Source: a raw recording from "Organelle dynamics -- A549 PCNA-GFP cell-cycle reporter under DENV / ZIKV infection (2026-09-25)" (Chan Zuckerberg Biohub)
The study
The archive films live A549 human lung adenocarcinoma cells, endogenously tagged with PCNA-GFP, either uninfected (well C2) or given dengue (C3) or Zika virus (C4) at MOI 5, with 33 fields per condition. Seeding was 70,000 cells per well. Imaging was in 3D on the mantis correlative label-free and light-sheet microscope.

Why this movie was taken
It is one of many fields recorded to follow organelle and cell-cycle dynamics during infection; it was not chosen for what it shows. This field is from dengue well C3. Left panel: PCNA-GFP (white), a cell-cycle reporter that marks DNA replication foci in S phase. Right panel: label-free phase of the same field, one plane. No channel reports which cells are infected. There are 91 frames, 30 min apart, from 3 to 48 h after infection; virus was added before filming began. Scale 0.227 µm per pixel. Fluorescence is a projection that may not span the full cell depth, shown with gamma 0.55 and fixed contrast; the brightest parts can saturate. Bleaching, drift and focus are uncorrected. Fields of one well can overlap, so they are not independent replicates.

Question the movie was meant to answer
Do the PCNA-GFP signal and the appearance of the cells change over time after exposure to dengue virus, and if so, how and when?

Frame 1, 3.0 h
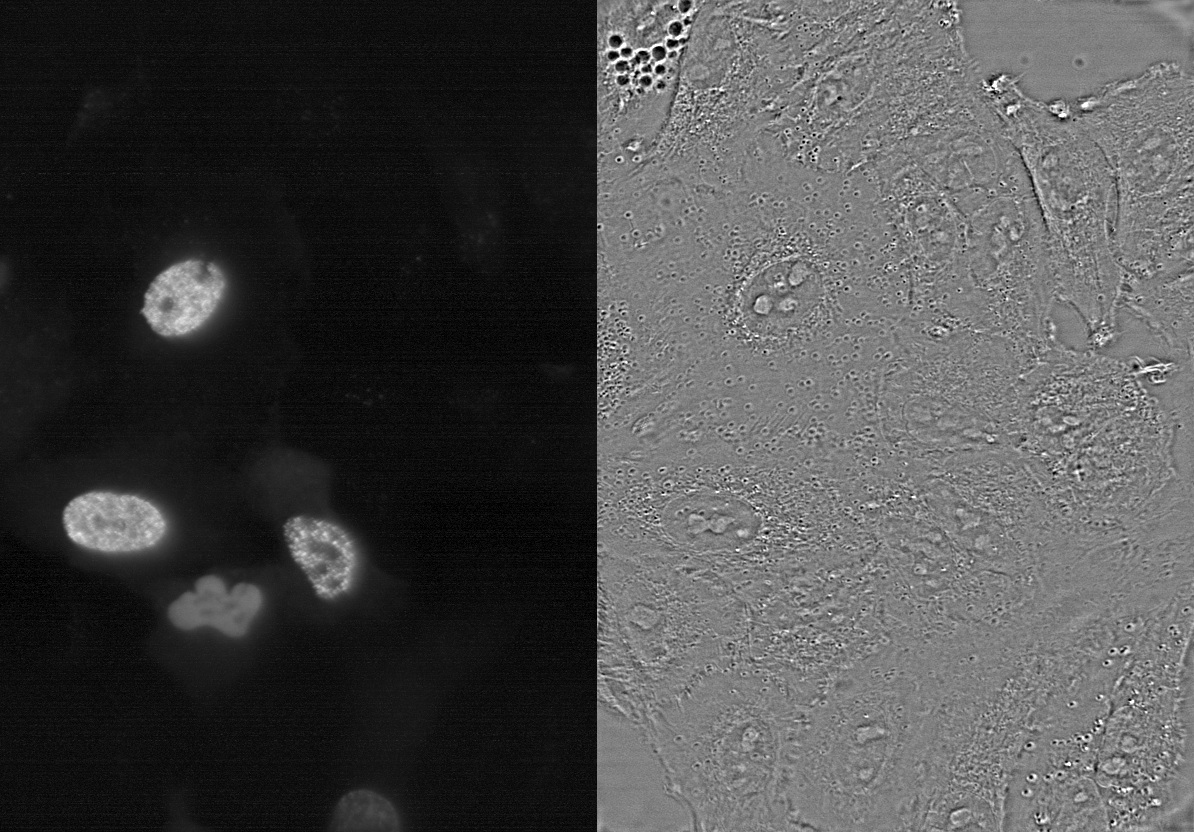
These A549 cells form a nearly confluent epithelial sheet, with spread cytoplasm, prominent nucleoli and many small vesicles or droplets, some probably lipid. PCNA is the ring-shaped clamp that holds DNA polymerases on their template. It is largely diffuse in the nucleus outside S phase and gathers into foci where clusters of replication forks are active. Dengue is an RNA virus that, from other work, replicates on remodelled ER membranes in the cytoplasm and does not need host DNA synthesis. Any effect on PCNA would therefore be indirect, through stress, altered cycling or death.

At 3 h, three bright nuclei are replicating DNA. Two carry dense, fine PCNA texture around nucleolar gaps, while the smaller one has coarser foci spread between wide, dark nucleoli; all three could be fairly early in S, and one frame cannot order them. A neighbouring lobed nucleus holds smooth, moderate PCNA and is probably in G1 or G2; its shape alone does not indicate infection. Most nuclei visible by phase have little PCNA signal, so they may be quiescent or in G1, express little tagged protein, or lie outside the projected depth. The cells are flat and attached, with no overt cytopathic change, as expected while virus would still be entering and beginning translation. Which cells are infected is unknown.

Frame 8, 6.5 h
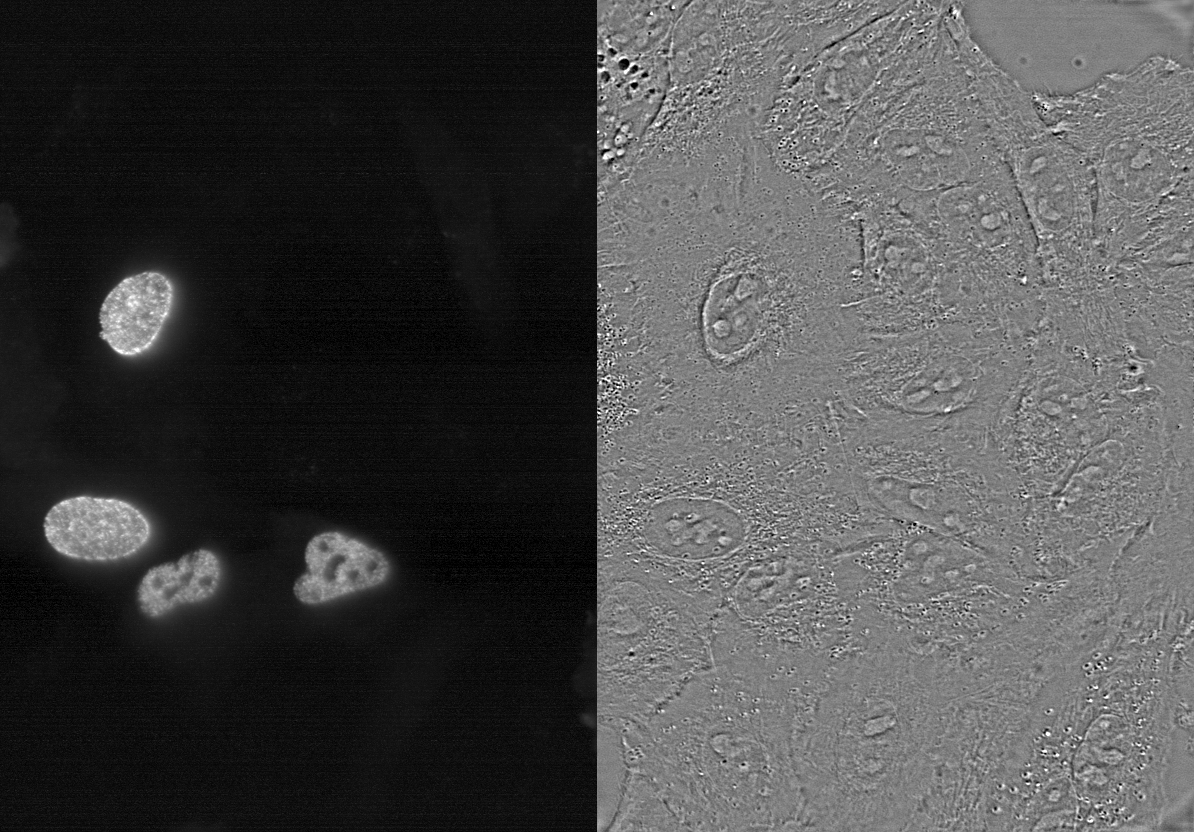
DNA replication advances normally in the few cells with bright PCNA. The lobed nucleus enters S phase between 4 and 4.5 h: its clamp is smooth at 4 h, is loaded into distinct foci around unlabelled nucleoli 30 min later, and these then become a finer, denser texture. This places the cell in G1 beforehand rather than G2.

The smaller nucleus follows the same course, its separated foci filling in as it enlarges, so it too was probably early in S at 3 h. The two oval nuclei instead appear to move from early toward mid S. Their nucleolar gaps fade and PCNA collects along the nuclear rim by 6–6.5 h, consistent with forks reaching peripheral heterochromatin, known to replicate later.

The sheet stays attached and cells partly close a small gap. Thus any early dengue infection has not visibly blocked S entry or progression here, though infection status remains unknown. Droplets look sparser, but focus could explain that.

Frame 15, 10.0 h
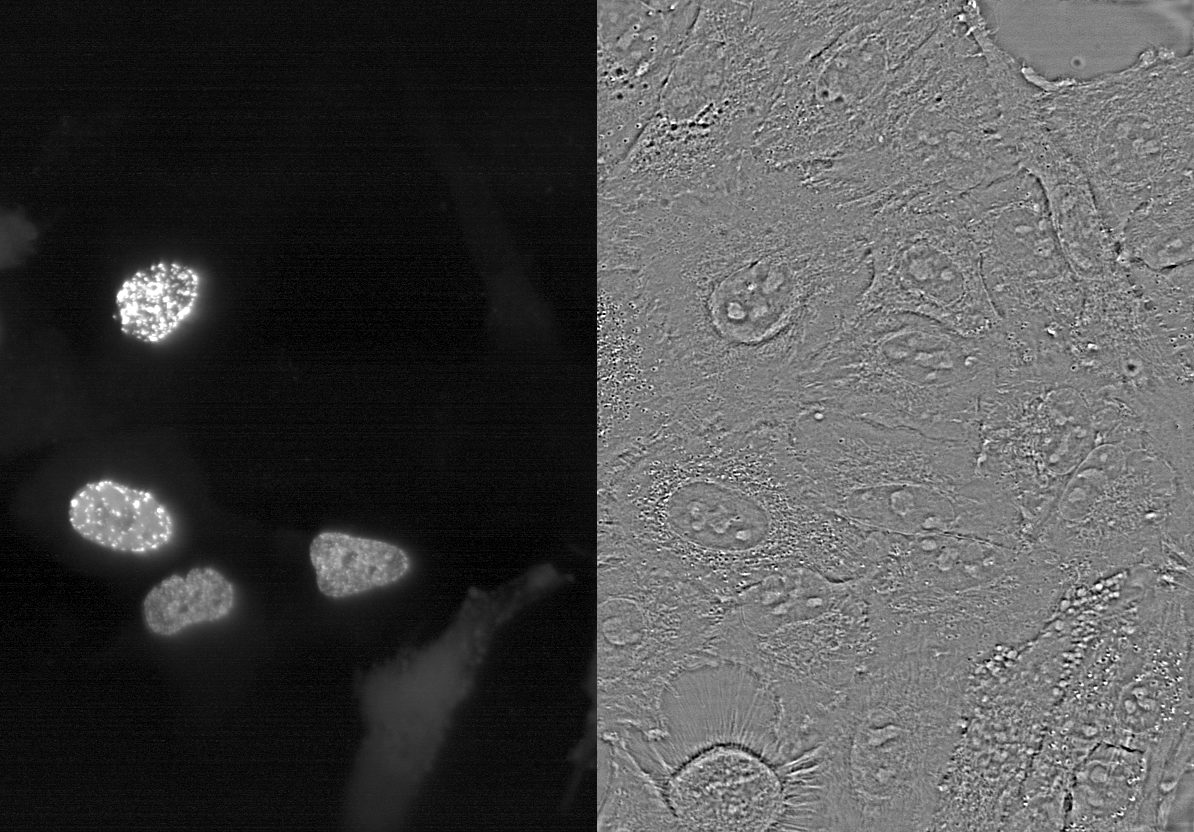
The two oval nuclei advance from mid into late S phase, while their two neighbours replicate a few hours behind. From about 8 to 9.5 h, PCNA in the oval nuclei gathers from fine texture into large, bright foci, probably clusters of forks in late-replicating heterochromatin. By 10 h the lower one keeps only scattered foci, mostly near its rim, over a smooth nucleoplasmic pool: clamps are coming off finished DNA, and S phase is nearly over. The upper one still has many coarse foci. In the other two nuclei, nucleolar gaps shrink as the fine texture persists, consistent with early-to-mid S.

Division also continues. Near the lower edge a vesicle-rich cell is round at 8 h with a bar across it that is probably a metaphase plate, and cells there have respread by 9.5–10 h. A neighbour retracts to a thin spindle at 8.5 h, is rounded by 9 h and spreads by 9.5 h with dim PCNA throughout and no foci, as a cell just out of mitosis would. Another cell rounds at 10 h, held by retraction fibres, which favours mitosis over death, though chromosomes are unclear. Dengue has therefore not visibly stalled cycling here.

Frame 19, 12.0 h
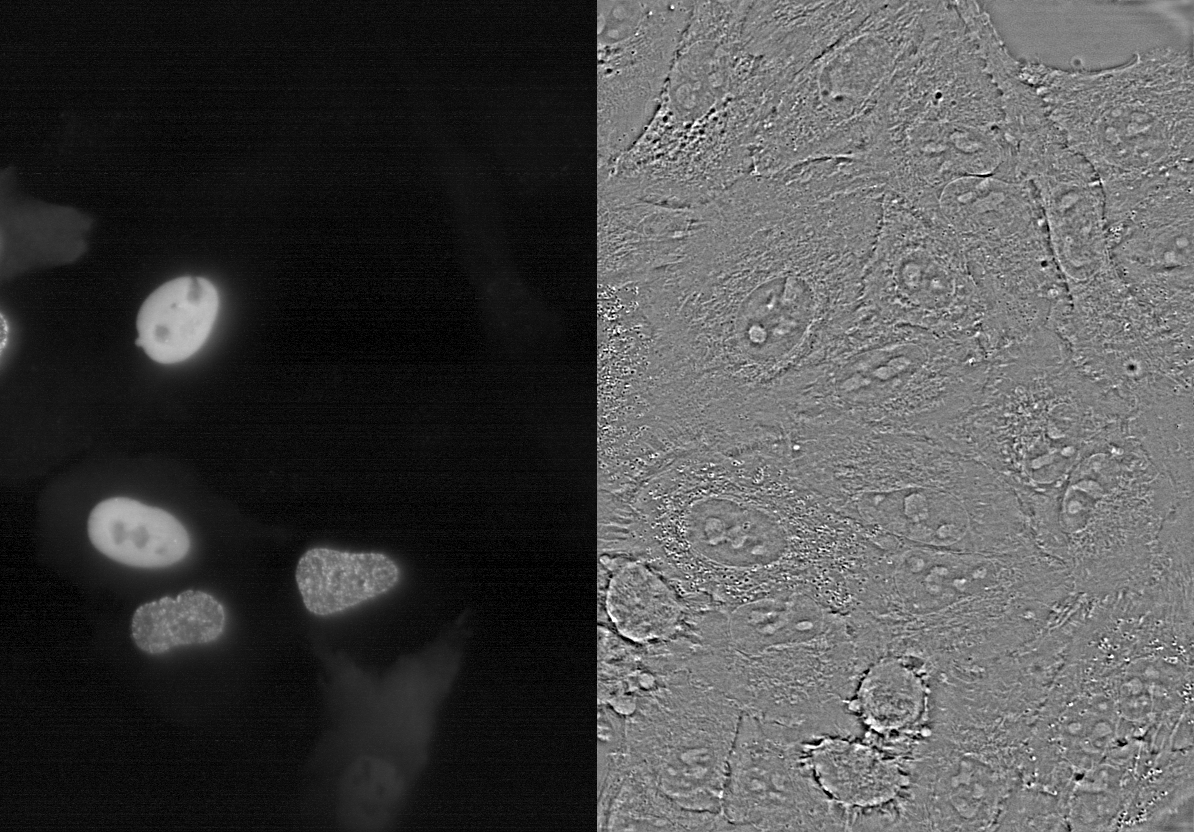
Both oval nuclei complete S phase and enter G2. The lower one releases almost all its clamps between 10 and 10.5 h. The upper one drops from many coarse foci to a few large ones at 10.5 h, then to a few specks by 11 h. PCNA now fills each nucleoplasm evenly and nucleoli again stand out as gaps, as expected once the last forks finish and the clamp is unloaded rather than lost. Since both were already replicating at 3 h, S phase lasted at least 7.5–8 h. Their two neighbours keep dense, fine foci, now also along the rim, suggesting mid S.

The cell that rounded at 10 h was indeed in mitosis: it forms two daughters by 10.5 h that flatten by 11 h. Two more round at 11.5 h. One is a blebbing pair by 12 h, probably late cytokinesis, and the one at the left edge has also become two smaller rounded bodies, probably another division. The dim cell that spread at 9.5 h shows a PCNA-enriched nucleus with dark nucleoli by 11–12 h, so it is re-importing the clamp after mitosis. Dengue exposure has visibly blocked neither replication completion nor division here, though infection remains unmarked.

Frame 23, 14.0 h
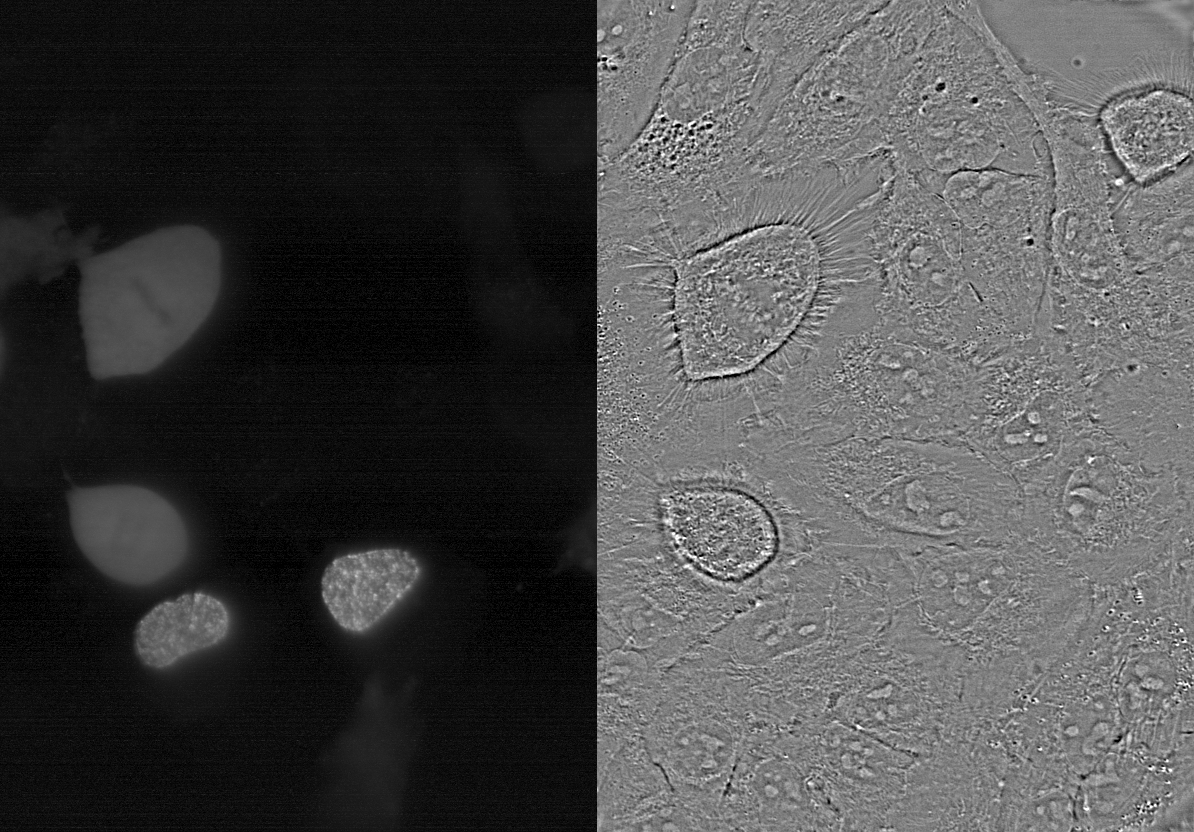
Both cells whose nuclei completed replication now enter mitosis together. Until 13.5 h PCNA stays smooth and nuclear, with nucleoli still visible; by 14 h it fills each rounded cell at lower intensity. Nuclear envelope breakdown explains this: the unloaded clamp escapes into the whole cell volume, so the dimming is probably dilution, not loss. In the upper cell, a dark bar in the PCNA signal is probably condensed chromosomes aligned as a metaphase plate. The lower cell shows no clear plate, so its stage is uncertain: a plate could lie face-on or out of the projected depth. Retraction fibres hold both to the substrate, which argues against death. G2 thus lasted roughly 3–3.5 h in the lower cell and 2.5–3 h in the upper.

The other two nuclei keep dense foci, somewhat coarser in the right-hand one, about 9.5 h after the lobed nucleus began S. The cells rounded at 12 h are flat by 12.5 h, while another rounds beside the gap. Dengue exposure has not visibly imposed a G2 block on these two cells, though their infection status is unknown.

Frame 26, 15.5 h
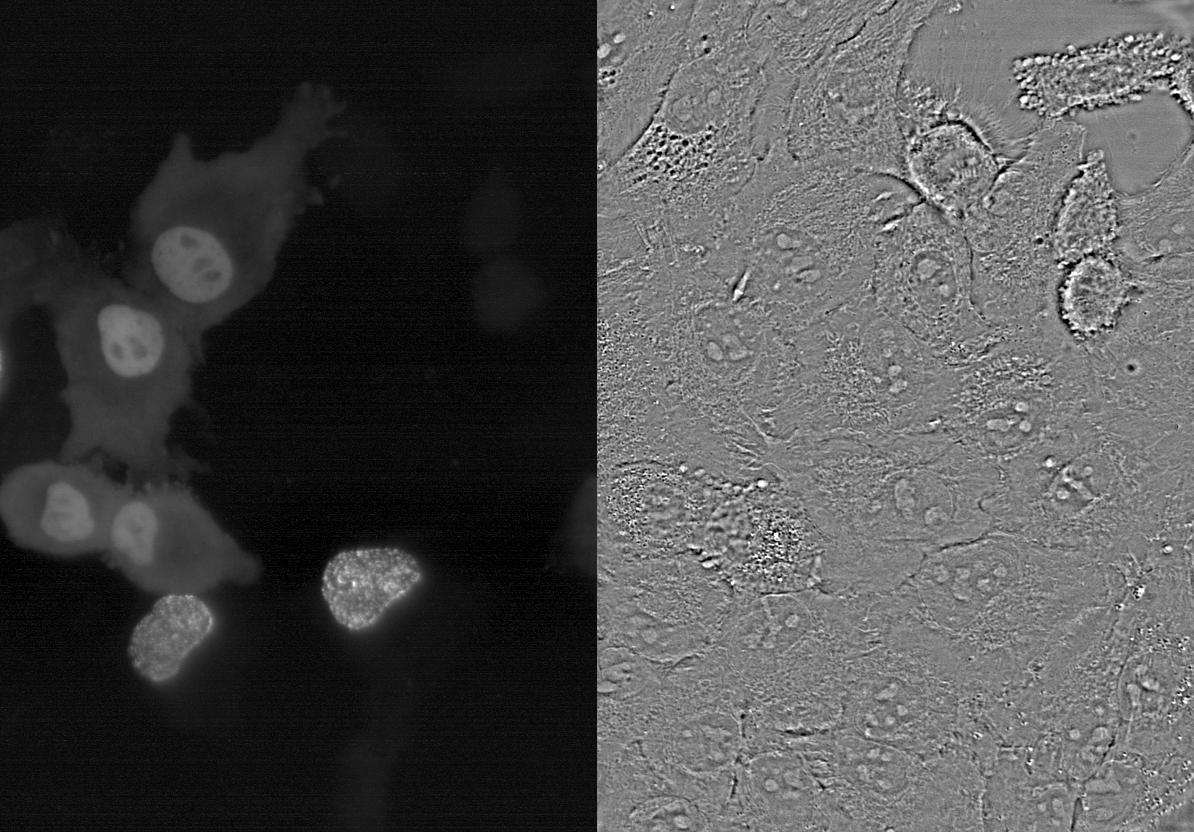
Both mitotic cells complete division and their four daughters enter G1. By 14.5 h each has split in two, and PCNA is already concentrated in small nuclei: the nuclear envelopes have resealed and import has restarted. Much of the clamp remains in the cytoplasm, so re-import is incomplete. The upper daughters lose their marginal blebs, spread and enlarge their nuclei, and nucleolar gaps grow distinct by 15–15.5 h as nucleoli probably reassemble. The lower pair stays thicker and granular with smaller, less rounded nuclei. No daughter shows replication foci.

The two S-phase nuclei keep dense foci, with larger bright spots in the right-hand one, probably moving toward late S about 11 h after the lobed nucleus began.

The rounded cell beside the gap appears to divide by 14.5 h, another nearby forms a pair by 15–15.5 h, and a third rounds. The gap widens locally, probably as cells retract. Exposure has not visibly blocked mitotic exit here.

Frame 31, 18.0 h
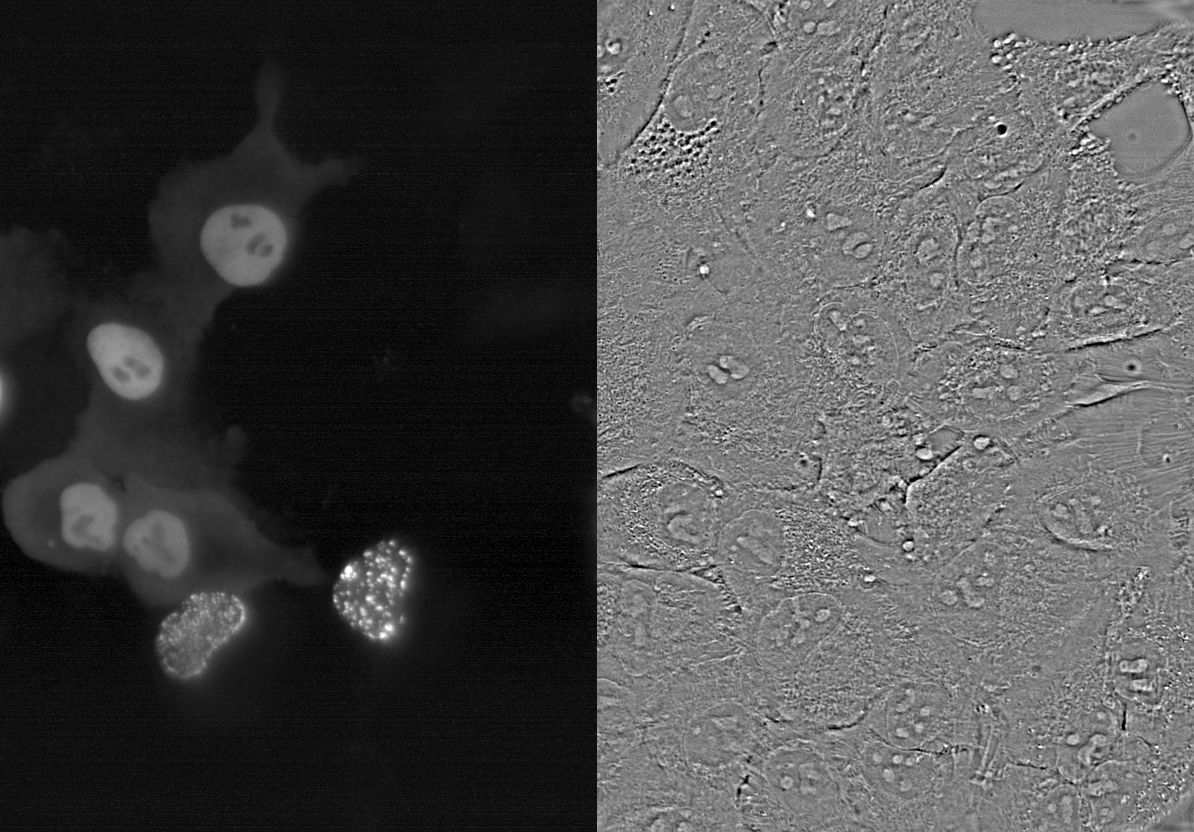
The two remaining S-phase cells are moving through replication on different schedules. From 16.5 to 18 h, PCNA in the right-hand nucleus consolidates from dense texture into large, separated, very bright foci, the late-S pattern the oval nuclei showed earlier. Its neighbour keeps finer foci and a bright rim, suggesting mid-to-late S, though its texture too has been coarsening since about 15 h. They have replicated for at least 15 h and about 13.5 h respectively. That is not clearly slow for this line: four S phases followed in uninfected fields of the same dataset took 12.5–15 h from first foci to smooth PCNA. Nothing here calls for a viral or stress-induced delay.

The four daughters stay in G1, without foci. The upper pair's nuclei become brighter and rounder as the cytoplasm fades and thins, consistent with continued PCNA import plus spreading. The lower pair retains more cytoplasmic clamp.

Beside the gap, a probable further division yields two rounded cells at 16.5 h that flatten by 17 h, and spreading cells cover much of the gap. A central cell retracts at 17.5 h and blebs along a cleft at 18 h: probably cytokinesis, though injury is possible.

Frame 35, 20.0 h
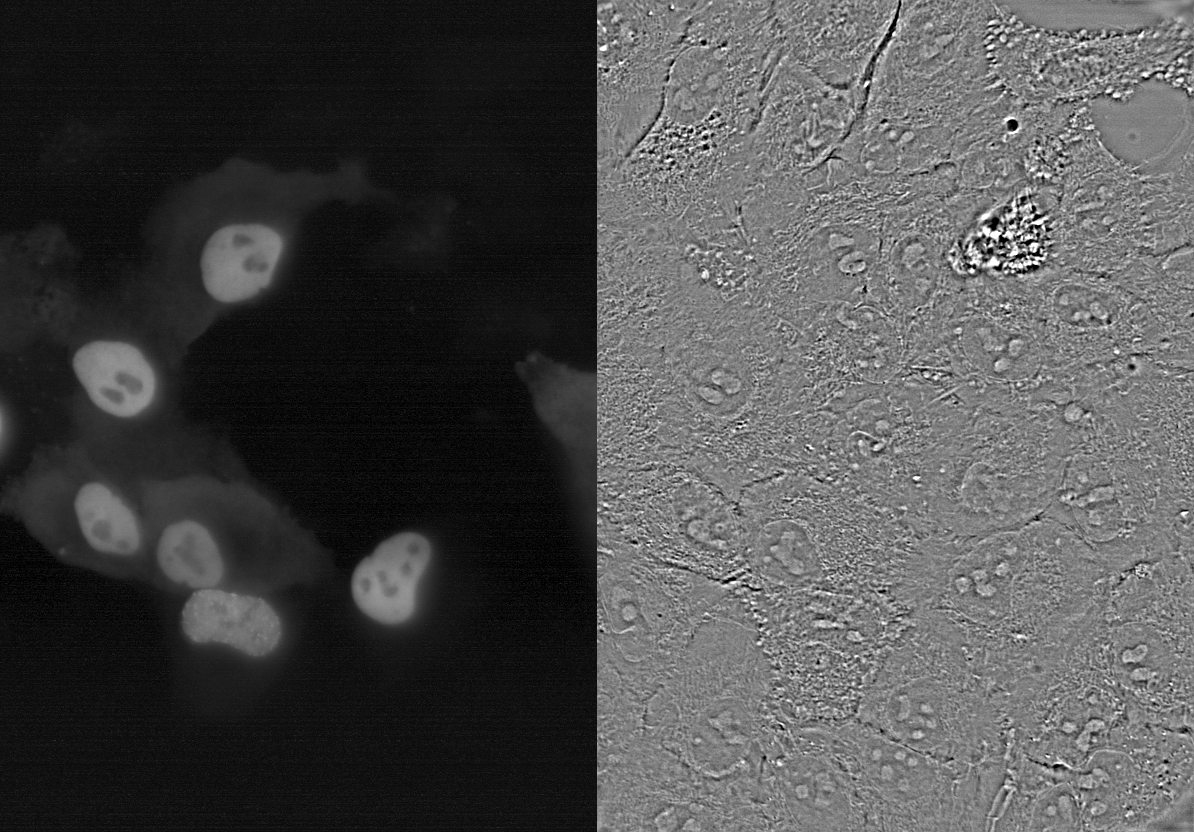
Both remaining S-phase cells finish the bulk of replication within about an hour of each other. The right-hand nucleus unloads nearly all its clamps between 18 and 18.5 h: its large foci give way to smooth PCNA with clear nucleolar gaps, and the few leftover rim specks fade by about 19.5 h, placing it in G2. Its neighbour's foci also dim sharply from 18 to 18.5 h, and by 19–19.5 h the overall texture is as smooth as before its S phase. It still keeps faint specks, mostly at the rim, so it is at the very end of S or in G2 with a few clamps left on DNA. Their S phases, at least 15.5 h and about 14.5 h, are close to the 12.5–15 h seen in uninfected cells of this dataset. The four daughters remain without foci in G1.

The central blebbing cell flattens by 18.5 h, which favours cytokinesis over injury. A PCNA-bright rounded cell at the right edge respreads by 19 h, perhaps after division.

Beside the gap, another cell rounds with blebs at 18.5 h, then stays compact, coarsely granular and irregular through 20 h without forming a clear pair. This is probably death, though abnormal mitosis is possible, and a single cell does not establish a dengue effect.

